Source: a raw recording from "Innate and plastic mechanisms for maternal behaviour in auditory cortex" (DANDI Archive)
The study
Mouse pups away from the nest emit ultrasonic distress calls, and virgin females can learn to retrieve them while co-housed with a mother and litter. The authors image calcium in excitatory or inhibitory neurons of the auditory cortex of female mice during pure tones, pup calls and calls made faster or slower, to ask how much call sensitivity is innate and how experience and oxytocin shape it.

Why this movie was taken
It is one of many recordings made to compare cortical responses across sounds and animals, not chosen for its content. Pup-experienced virgin female EV17 (C57BL/6), left auditory cortex in vivo; two-photon imaging of a calcium indicator (type not recorded) in excitatory neurons; a cell brightens as calcium rises with firing. Pup calls morphed in tempo (changed interval between syllables) were played, but sound times are not stored. One grey panel, 3.9 frames per second, 232 frames, 0 to 59.14 s, from raw frames 217-450 of 1220. A centred 3-frame running mean (0.8 s) blurs fast events; slight spatial smoothing; fixed contrast, gamma 0.7. Motion and bleaching are uncorrected, so shifts of the tissue or focus can mimic brightness changes. Scale not recorded; the picture may be rotated or mirrored.

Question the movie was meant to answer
Do excitatory neurons in this field change in brightness while morphed pup calls are played, and if so which and when?

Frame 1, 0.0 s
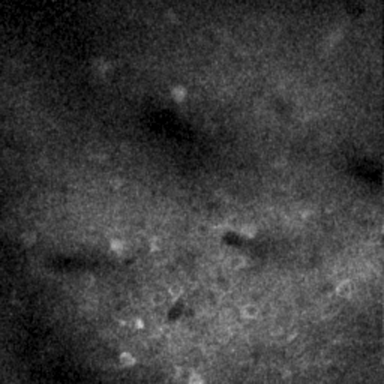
Excitatory neurons of the left auditory cortex, mostly pyramidal cells, sit here in a dense mesh of their own dendrites and axons, threaded by blood vessels. Sound reaches them through thalamic input and recurrent cortical connections. When a cell spikes, voltage-gated channels admit calcium, the indicator brightens, and the signal fades as calcium is pumped out, so brightness is a slow, smoothed trace of firing. Pup calls are rhythmic strings of syllables, and changing the interval tests whether neurons prefer the natural tempo or tolerate a wider range. In this female, pup experience may already have shaped that tuning.

At this moment most cells blend into a diffuse glow, probably from indicator in the neuropil, which suggests low calcium or weak labelling. A few somata show as rings, as expected when the indicator stays out of the nucleus. Several compact cells are brighter and look filled, including one beside a large dark band; they could be active, strongly expressing, or cut off-centre by the focal plane. The dark bands and oval gaps are probably vessels, which lack indicator and shade the tissue beneath. A single frame gives only resting contrast, so no cell can yet be called responsive.

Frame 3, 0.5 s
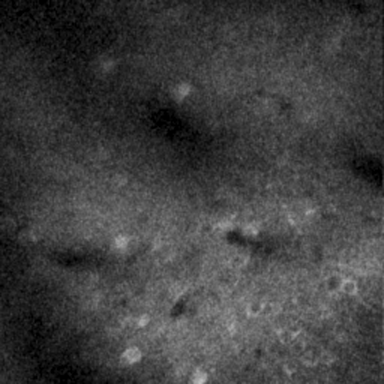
The cortex moved under the objective over this half second, and that movement explains most of the change better than firing does. Neurons and vessels shift together in one direction, as expected when the brain moves within the skull with a change in posture, breathing or locomotion (the animal's behaviour is not recorded here).

The tissue probably moved in depth too. The vessel beside the bright pair of cells now shows a longer dark profile, and since it carries no indicator, calcium cannot have changed it. Meanwhile, a small ring-shaped soma next to another vessel and a compact cell farther away fade into the neuropil, other rings emerge nearby, and one bright soma changes from a partial to a fuller outline. The focal plane is probably cutting these cells at new levels, through more or less of the indicator-poor nucleus. Small calcium changes could be hidden beneath this, but no cell shows a clear response yet.

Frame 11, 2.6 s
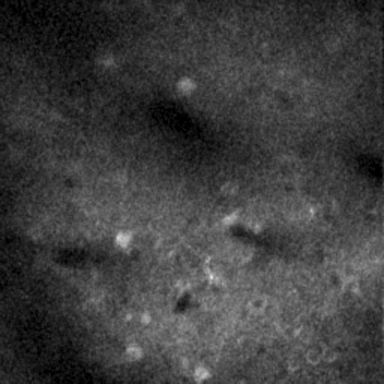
Two kinds of change follow one another here, and the first probably includes firing. Between about 0.8 and 1.5 s, the round soma below the two compact cells, near the vessel-poor margin, brightens strongly along one rim, while a cell at the field edge and a small compact neighbour also rise; the soma beside the large dark band brightens by about 70% over the same second. By 2.3 s all have dimmed. The rest of the field stays fairly stable during the rise and these cells lie far apart, so a brief calcium transient from shared input is possible. The crescent shape, and a ring-shaped neuron elsewhere losing its outline at the same time, keep a tilt of the focal plane open.

Around 2.3 s the cortex shifts again. The vessel beside the bright pair changes profile just as a branched process, probably dendrite or axon, appears in the nearby neuropil and the compact cell beside another vessel, dim at 1.8 s, brightens. This neurite most likely entered the plane; it did not grow. The compact cell's brightening may be calcium, but its timing favours refocusing.

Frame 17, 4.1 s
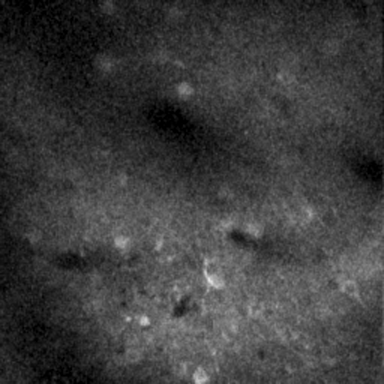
The tissue drops to another depth again, and one neuron is revealed more completely. From about 3.3 s the branched process noted earlier joins a crescent of cytoplasm and sends a thin branch toward the neighbouring vessel. This makes it more likely a proximal dendrite leaving a soma than an isolated axon. Its sudden appearance means the focal plane now runs along it, since neurites do not grow this fast.

Other cells change at the same step. The filled soma beside the left-hand vessel dims and shrinks, the round soma near the lower margin fades to a faint ring, and the ring-shaped neurons near the field edge lose their outlines, while the vessel beside the bright pair shortens. Opposite changes alongside an indicator-free vessel point to refocusing. Calcium decay could add to the dimming, and firing could add to the dendritic neuron's brightness, which holds to 4.1 s, but neither can be separated from movement here.

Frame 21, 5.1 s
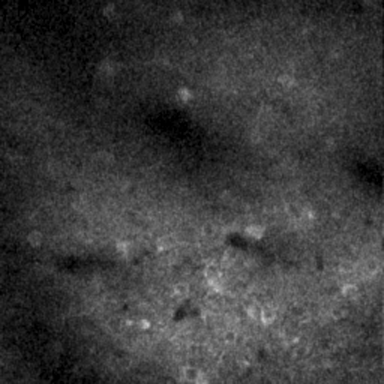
The focal plane sweeps gradually through the dendritic neuron and then leaves it, which supports the earlier reading that this is a soma with proximal dendrites. Between 4.4 and 4.9 s its upper process shows a fork and a second thin process runs from the opposite side past the neighbouring vessel. By 5.1 s both processes have nearly vanished and the soma is a faint, patchy outline. Calcium clearance could dim the cell, but would not by itself replace the whole arbor with a different profile.

Its neighbours agree. Two adjacent ring-shaped neurons emerge one after the other, the first by 4.4 s and the second by 4.9 s; the second then brightens along one side as the first loses its ring, probably because they lie at slightly different depths. The nearby vessel gains a side lobe, a soma at the field edge opens into a ring-like profile, and the round soma near the lower margin is lost in the neuropil. The second ring's brightening could include firing, but in this half second refocusing is the simpler explanation.

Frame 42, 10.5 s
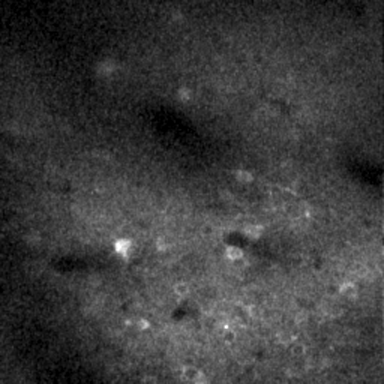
Several neurons now probably fire, and three of them brighten together. The second of the two adjacent ring-shaped neurons flares at 6.1 s, fades by half at 6.9 s and is a faint ring again at 8.7 s. The ring-shaped neuron against the central vessel, nearly invisible at 7.9 s, peaks at 8.7 s and has lost two thirds of its signal by 9.7 s. A sharp rise and a slower, smooth fall are what calcium entry and then pumping should produce.

At 10.2 s the soma beside the left-hand vessel starts to rise, and by 10.5 s it is the brightest cell in the field, its cytoplasm lit into a tapering stub that is probably a proximal dendrite. The ring-shaped neuron against the central vessel brightens again in the same frame, and so does another soma between that vessel and the large dark band, although the three cells lie far apart. Shared input could recruit them together. A thin neurite appears at the same time, so a small change of depth may add to the step, but the compact cells and the ring-shaped soma above the small vessel stay in view.

The dendritic neuron has meanwhile dissolved into neuropil. Without sound times, none of these events can be tied to a call.

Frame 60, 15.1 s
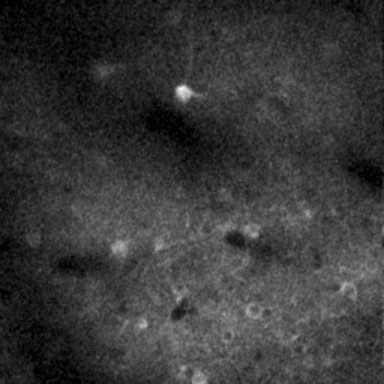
The three neurons that brightened together clear their calcium at different rates, and another neuron then fires. The ring-shaped cell against the central vessel and the soma beyond that vessel peak at 10.8 s, and each loses half its signal in about 0.8 s while fading in place. Part of the left-hand soma reaches saturation between about 10.8 and 11.5 s; it falls to under half by 12.5 s, rises again to a smaller peak at 13.3 s and is a weakly bright cell without its stub by 15.1 s. That rebound suggests a second, weaker bout of spikes while the first load was still being pumped out. The focal plane wavers too, so the exact size of each step is uncertain.

The soma beside the large dark band, dim at 12.8 s, rises gently to 13.8 s and then flares between 14.1 and 15.1 s, with a short lateral process and a faint, thin one leading away, probably dendrites. Calcium entering soma and dendrites during a spike burst fits this jump. A focal shift may contribute, since a ring-shaped neuron sharpens and fine neurites appear elsewhere at about the same time. The left-hand cell fades as this one flares, so the two do not peak together; whether they respond to different calls cannot be told.

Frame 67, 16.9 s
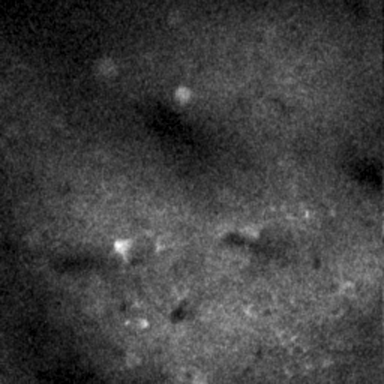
The soma beside the large dark band probably clears its calcium load as the left-hand soma brightens again. The first cell dims gradually through 16.6 s while keeping its lateral process, as expected when pumps remove calcium after spiking slows. By 16.9 s it is a paler, round profile without the process. Thin dendrites can clear calcium faster than somata, but the central vessel lengthens at that same step, so the plane probably left the dendrite.

The left-hand soma rises modestly from about 15.6 s, then jumps at 16.9 s into a bright, angular cell body with a tapering process, probably a proximal dendrite. The last jump coincides with the vessel's change, and the neuron at the field edge has also faded since 15.4 s, so the tissue was moving and some of the step may be refocusing. Renewed firing is still likely: the cell has already flared twice and decayed between, as a neuron firing in bouts would.

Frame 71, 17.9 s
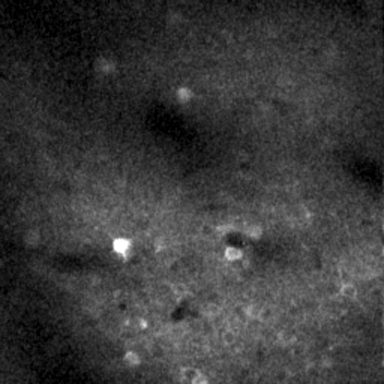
The left-hand neuron is probably firing in a sustained burst, filling its soma with calcium faster than pumps can remove it. From 16.9 s it brightens until most of its cell body saturates by 17.2-17.4 s, while keeping nearly the same angular outline and tapering process. By 17.9 s faint thin processes also leave other sides of the soma, as expected of proximal dendrites on a pyramidal cell. Saturation now hides any further rise.

Two other neurons join within a second. The round soma below the compact cells brightens from 17.2 s and peaks at 17.7 s. The ring-shaped neuron against the central vessel, almost invisible at 17.2 s, rises steeply from 17.4 s and is one of the brightest cells by 17.9 s, with cytoplasm lit around its nucleus. It did the same at 8.7 and 10.8 s, so a third spike burst is more likely than a chance refocusing. The vessel beside it does become shorter and darker at 17.7 s, so a change of depth may add to its rise. The three onsets are staggered by a few tenths of a second, which the averaging leaves uncertain, so shared drive is possible.

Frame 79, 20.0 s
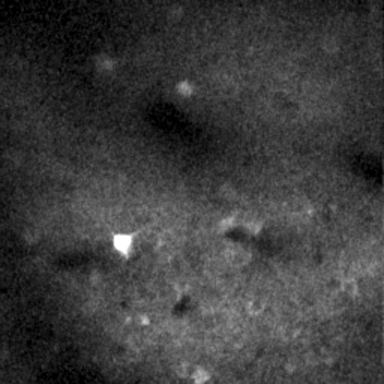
The left-hand neuron keeps a high calcium load for about three seconds, in which its companions clear theirs, so it is probably still spiking. The ring-shaped neuron against the central vessel peaks at 18.2 s and has lost half its signal 0.8 s later, the same fall as after its earlier flares. The round soma below the compact cells halves within a second of its 17.7 s peak. Both dim smoothly in place, which is what calcium clearance looks like, although the vessel's profile also changes slowly, so drift may add to the loss.

The left-hand soma dips by 18.7 s, when its bright outline shrinks by about a third, then widens through 20.0 s into an angular body with a basal-looking stub and a thin process leaving an opposite corner, a shape typical of a pyramidal cell and its proximal dendrites. A dip and recovery fit a pause and renewed firing. However, the new process appears at 19.7 s as the tissue begins its largest movement since the opening seconds, so the plane probably also cuts a wider part of the cell.

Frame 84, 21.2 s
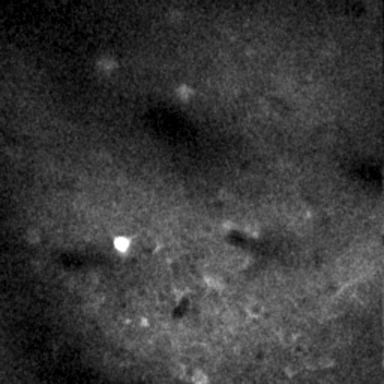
The left-hand neuron still holds a heavy calcium load, though it may be starting to clear it. Its soma stays saturated throughout, but the stub at its base recedes by 20.5 s while the process at the opposite corner lengthens, then shortens again. Loss of calcium would dim both, so this exchange points to the plane cutting the cell at a new angle. By 21.2 s the saturated area has shrunk and both processes are faint, which fits pumps outpacing entry, although drift could do the same.

The branched neuron between the central vessel and the small dark vessel, probably the dendritic cell seen earlier, returns at 20.2 s. Its process and cell body are sharpest around 20.5 s, then blur into a diffuse patch by 21.2 s. A nearby ring-shaped soma also sharpens by 20.5 s and fades at 20.7 s, while a thin neurite emerges near the field edge from 21.0 s. This sequence favours a sweep through depth over shared firing.

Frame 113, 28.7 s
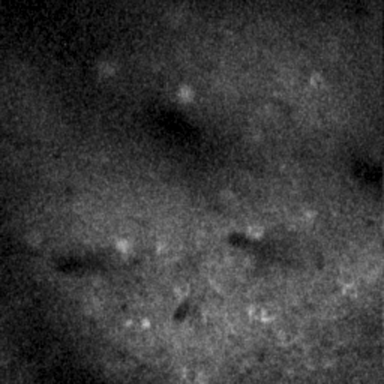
The left-hand neuron winds down its strong burst slowly, probably because spikes continue at a falling rate. Its soma shrinks towards the edge of saturation by 23.8 s, swells slightly again at 24.1-24.3 s, leaves saturation by about 26 s and is a pale cell with a blunt stub by 28.7 s. From the late swell it takes about 2.6 s to lose half its signal, whereas its own flare at 11 s halved in about 1 s. Slow clearance of a very large load could also stretch the fall, but neither the indicator nor this cell is always so slow.

The soma beside the large dark band fires briefly in between, probably: it doubles between 26.4 and 27.2 s and has lost about two thirds of that rise by 28.7 s. The ring-shaped soma below the compact cells appears at 23.0-23.6 s and is nearly gone by 25 s; here the field was refocusing, so its flare is uncertain. Both ring-shaped neurons of the pair brighten towards 28.7 s, and a distant soma beyond the large dark band lights up in that same frame, by firing, refocusing or both.

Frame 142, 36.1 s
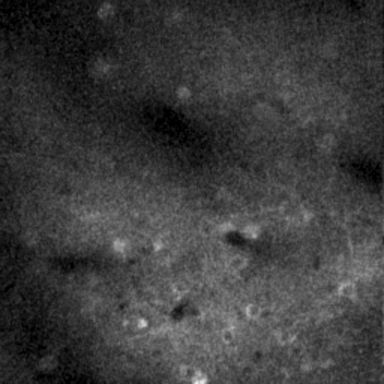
The left-hand neuron probably fires again in two weak bouts, far below its saturating bursts. Its soma is faint from 29.2 to 31.7 s, recovers slightly by 32.3 s, peaks at 33.0 s, dips by 34.3 s, peaks again at 34.8 s and is pale by 36.1 s. The soma beside the large dark band stays nearly level, so the rise is not shared. A long, thin neurite, probably a dendrite or axon, appears beside the central vessel at 32.3-33.5 s, so focus may have moved too. The soma brightens a second time as that neurite fades, which favours calcium without proving it.

At the start of this interval another neuron probably fires. The distant soma beyond the large dark band, dark at 28.4 s, peaks at 29.2 s and fades with a half-fall of about 1 s, the shape of a brief calcium transient. At the end, a soma near the dim corner of the field beyond the compact cells, dark until 35.6 s, is rising by 36.1 s.

The paired neurons show mainly slow drift: both are clear rings at 30.0 s, but by 36.1 s only the first remains, sharply cut through its indicator-poor nucleus. New rings below it and beneath the central vessel probably came into focus.

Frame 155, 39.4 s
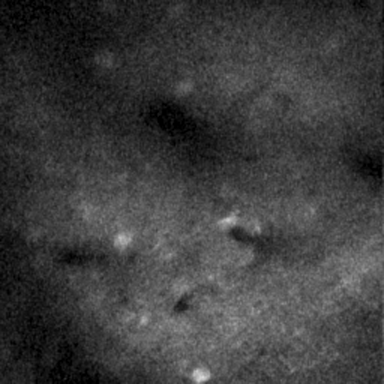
A different excitatory neuron probably fires briefly here: a soma above the left-hand vessel, lost in the neuropil at 37.1 s, shines at 37.9 s, peaks near 38.1 s and is almost gone by 38.9 s. A short spike burst followed by calcium clearance would explain this rise and the fall by half in about 0.5 s. The rest of the field changes little during the rise, and the two compact cells and the field-edge ring remain visible while the flare fades, which favours calcium over refocusing.

A second cell was active just before. The soma near the dim corner beyond the compact cells climbs through 36.4 s, peaks at 37.6 s and declines over the next two seconds, slower on the way up than a single brief burst would be, so it probably fired more than once.

The cortex then moves by 39.4 s. The compact cells dim and the ring-shaped neurons disappear together, while a soma beside the central vessel sharpens into an elongated profile, so the plane probably changed depth. The left-hand soma looks broader and brighter after this step; it had recovered slightly by 38.9 s, but renewed firing cannot be separated from refocusing. Without sound times, neither flare can be assigned to a call.

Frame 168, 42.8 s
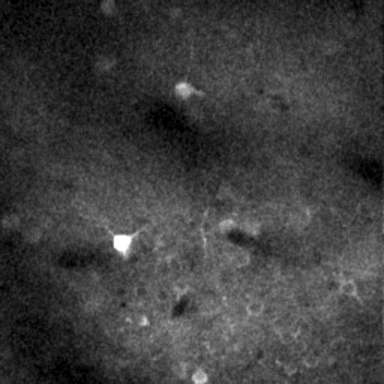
The left-hand neuron probably fires its third saturating burst, after those near 11 and 17 s, and calcium now lights its dendrites as well as its soma. The cell stays pale through 40.7 s, jumps by 41.0 s with two thin processes leaving opposite shoulders, and is largely saturated from 41.2 to 42.8 s, when a stub at its base is also clear. Spikes that spread back into proximal dendrites and admit calcium there would explain this. Most of the refocusing came earlier, when rings sharpened at 39.9 s; across the jump the rest of the field, including the central vessel and the field-edge ring, changes little, which strongly favours firing.

The soma beside the large dark band follows, rising at 42.2 s and flaring with its lateral process by 42.8 s, more than three times its level a second earlier. The field is very stable during this rise, so firing is the best explanation. A thin neurite beside the central vessel brightens over the same second and could be active too. Both cells are now bright together, so their alternation near 15 s was not a fixed rule; their onsets still differ by over a second, which argues against one synchronous drive.

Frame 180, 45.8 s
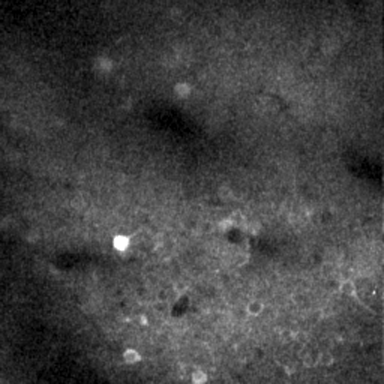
The left-hand neuron is probably passing its peak as spiking slackens. Its two shoulder processes are longest and clearest at 43.3-43.8 s. One is nearly lost by 44.8 s, the basal stub fades by 45.3 s, and at 45.8 s the soma is still saturated but smaller and rounder, with only one faint process. Thin dendrites have more membrane per volume, so pumps may empty them sooner than the soma, but faint processes also slip easily out of the plane, and saturation hides any early somatic fall.

The soma beside the large dark band also declines, losing its lateral process by about 44.3 s and ending as a pale disc. The central vessel looks similar at 43.8 and 45.8 s, suggesting similar depth, while both neurons are dimmer or smaller at the later time. That favours calcium clearance over drift.

As they fade, another neuron probably fires. The ring-shaped soma below the compact cells, the same cell as the round soma near the lower margin, appears at 43.5-44.3 s, fades by 44.8 s, and by 45.8 s is about twice as bright as before. Refocusing may have brought its rim into view at first, but at similar depth the extra brightness needs more calcium.

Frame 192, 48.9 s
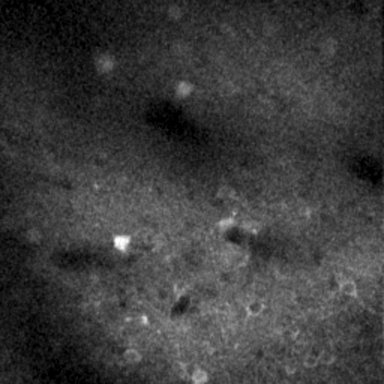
Two neurons probably fire here while the left-hand neuron clears the rest of its third burst. The ring-shaped soma below the compact cells peaks at 46.1 s, its cytoplasm bright around an indicator-poor nucleus, and has lost two thirds of its signal by 47.1 s; a smaller rise follows at 47.9 s. The soma beside the large dark band, pale at 46.3 s, nearly doubles by 47.1 s, reaching almost 90% of its earlier flare, and declines slowly afterwards. These two cells peak a second apart and most of the field stays stable between the peaks, so firing is more likely than a sweep in depth. Some refocusing does occur, since the ring-shaped neuron beyond the small dark vessel fades at 46.9-47.4 s and returns by 48.4 s.

The left-hand soma is still saturated, and its bright area recovers slightly at 46.6-46.9 s, which could be a few more spikes or the same refocusing. It then narrows, and by 48.9 s it is a patchy, angular body tapering to a short stub, as expected of a pyramidal soma as the indicator signal falls. The neighbouring ring has returned by then, yet this soma is clearly dimmer, which favours clearance over drift.

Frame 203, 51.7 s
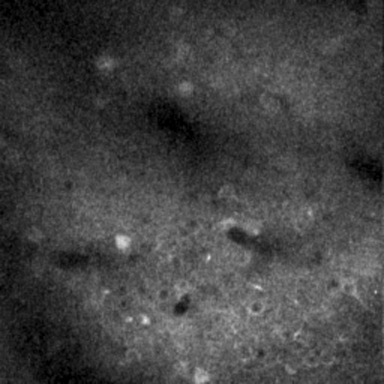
The left-hand neuron keeps clearing calcium from its third saturating burst, and no new burst interrupts the decline. Its soma dims gradually from a near-saturated, angular body at 48.9 s to a paler, rounder one with a blunt stub by 51.7 s. A thin shoulder process is still faintly visible around 50.2 s and then disappears. The central vessel has a similar elongated profile at 49.9 and 51.7 s, suggesting similar depth, yet the soma is clearly dimmer at the later time, which favours clearance over drift. A fall this slow, taking over three seconds to halve, probably includes spikes that are petering out. The soma beside the large dark band also fades slightly.

The ring-shaped soma below the compact cells dims further by 49.4 s while the field stays stable, so it is probably still losing calcium rather than leaving the plane.

From 51.2 to 51.7 s several tiny bright spots and a short streak light up together in the neuropil, widely separated, probably pieces of dendrite or axon. Most of the field changes little meanwhile, so brief calcium entry into neurites, perhaps from shared activity, is the likelier reading; a slight refocus that sharpened some dark gaps cannot be excluded.

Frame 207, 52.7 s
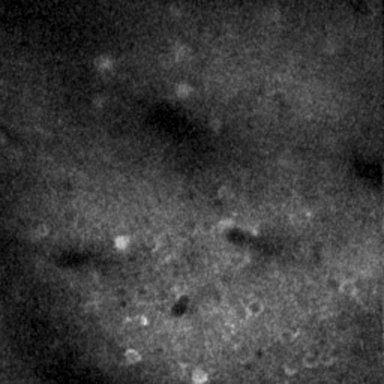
The neurites that lit up in the last note lose their signal together, which fits a brief calcium entry now being cleared. Their spots and streak are dimmer by 52.0 s and nearly gone by 52.5 s, a fall as quick as the averaging can show, while the compact cells, the ring-shaped neuron beyond the small vessel and most dark gaps keep their outlines. A thin neurite can also slip out of the plane, so refocusing remains a weaker possibility.

The ring-shaped soma below the compact cells brightens as the neurites fade, with a lit cytoplasmic rim around its indicator-poor nucleus by 52.2 s and a peak at 52.5 s. Because the surrounding field is among the most stable of the movie, another short bout of firing is the simplest explanation, though this cell's rim is also sensitive to small changes of depth.

The left-hand neuron shows no new burst. Its soma stays fairly bright, only slightly paler, but becomes rounder as its basal stub disappears by 52.7 s; calcium is probably still being cleared. The soma beside the large dark band also changes little.

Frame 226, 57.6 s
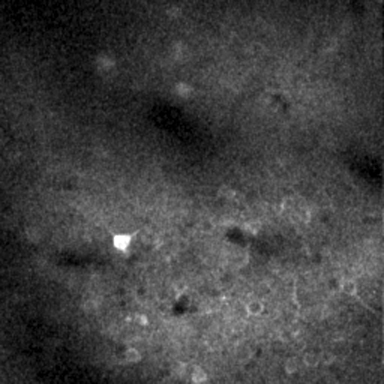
The left-hand neuron probably fires its fourth saturating burst, after pumps had nearly cleared the third. Its soma fades steadily from 52.7 s to a pale, blurred disc by 56.1-56.8 s, then within 0.8 s becomes saturated, with thin processes at both shoulders and a basal stub. Calcium entering the soma and proximal dendrites during a spike burst fits this jump. Fresh neurites and dark gaps elsewhere at 57.6 s show that the plane may also have shifted, which could help expose the processes. Yet the two compact cells, the ring-shaped neuron beyond the small vessel and the central vessel change little, so refocusing alone is unlikely.

The soma beside the large dark band has only a small rise at about 54.5 s, from a dim level and with the field stable, and does not flare with this burst, unlike at 42.8 s, so the two cells are not reliably recruited together. The left-hand neuron's saturating bursts, near 11, 17, 41 and 57 s, are unevenly spaced; selective call responses or spontaneous firing could both produce this.

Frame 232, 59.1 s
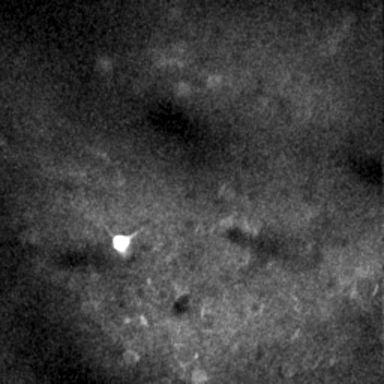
The left-hand neuron keeps its fourth calcium load through the end of the movie. Its last unsaturated patches fill by 57.9 s, and its shoulder processes and basal stub remain visible at 59.1 s, so calcium entry probably still matches or outpaces removal, though saturation hides the true course.

A second neuron probably fires during this burst. The ring-shaped soma below the compact cells brightens by 57.9 s, peaks near 58.4 s and has lost more than half its signal by 59.1 s. The compact cells and the ring-shaped neuron beyond the small vessel hold steady during the rise, and both the height and the fall match this cell's flares at 1.5 and 46.1 s, which favours calcium. The fall may be partly refocusing: from 58.4 s fresh neurite streaks appear, a new soma emerges near the large dark band, and the ring beyond the small vessel fades.

The soma beside the dark band still does not flare. The field thus contains one neuron with long bursts and several with brief, recurring transients, only partly overlapping, but without sound times none can be called call-responsive.

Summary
Excitatory neurons of the auditory cortex integrate thalamic and recurrent input; when they spike, calcium enters and the indicator brightens, then dims as pumps remove it. Firing here is sparse, and one neuron beside the left-hand vessel dominates. It has four saturating bursts: a short one at 10.2-11.5 s with a weaker rebound at 13.3 s, a long one from 16.9 s that winds down until about 29 s, a third from 41.0 s that declines from about 44-45 s until 56 s, and a fourth from 57.3 s, still saturated at the end. Weak bouts peak at 33.0 and 34.8 s.

Other neurons show brief, recurring transients. The soma beside the large dark band probably fires at 15.1, 27.2, 43.0 and 47.1 s. The ring-shaped neuron against the central vessel flares at 8.7, 10.8 and 18.2 s, with nearly the same fall each time. The soma below the compact cells, called round or ring-shaped depending on depth, is brightest at 1.5, 46.1 and 58.4 s. Single flares come from one of the paired rings (6.1 s), a distant soma (29.2 s), a corner soma (37.6 s) and a soma above the left-hand vessel (38.1 s). Brain movement causes many other changes, most clearly near 2.5, 20.5 and 39.5 s.

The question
The movie answers this partly. Excitatory neurons do change in brightness, most convincingly the left-hand neuron: its jump at 41.0 s comes while the rest of the field barely changes. The dark-band soma (43.0 and 47.1 s) and the soma above the left-hand vessel (38.1 s) also rise in a stable field. The central-vessel neuron and the soma below the compact cells are probable, because their flares repeat with one time course, although the latter is also sensitive to depth. No cell can be called call-responsive, because sound times are missing. In another recording of what appears to be the same field, during pure tones, the left-hand, dark-band and central-vessel neurons also fire, so their activity is not exclusive to calls. Tempo preference and any effect of pup experience cannot be judged.

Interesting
1. The left-hand neuron stays bright for many seconds, while other cells here lose half their signal in about 0.5-1.8 s and its own 11 s flare halves in about 1 s. Slow indicator kinetics alone are therefore unlikely; sustained, waning firing is the better explanation, though a very large load may clear more slowly. In mice trained on a sound, about 5% of layer 2/3 auditory neurons fire prolonged bursts to it (PMC7459331); whether this cell is similar is a guess. Cell-attached recording at lower gain would test it.

2. Three separated neurons, the left-hand cell, the central-vessel cell and a soma beyond that vessel, all start to brighten at 10.2 s, and neurite fragments light up together at 51.7 s. Shared input, perhaps a sound, could do this; a small focal shift at 10.2 s could add to the first. Motion-corrected recordings with time-stamped calls and silent trials would decide.

3. The left-hand neuron's proximal dendrites brighten with its soma at 41.0 and 57.6 s. Back-propagating spikes could load them, or the bright cell may simply make thin processes detectable. The dark-band neuron joins the third burst a second late and misses the fourth, so the two are not driven as a unit; I am unsure why with so few events. Volumetric imaging with a calcium-insensitive marker, plus running and pupil measurements, would help.

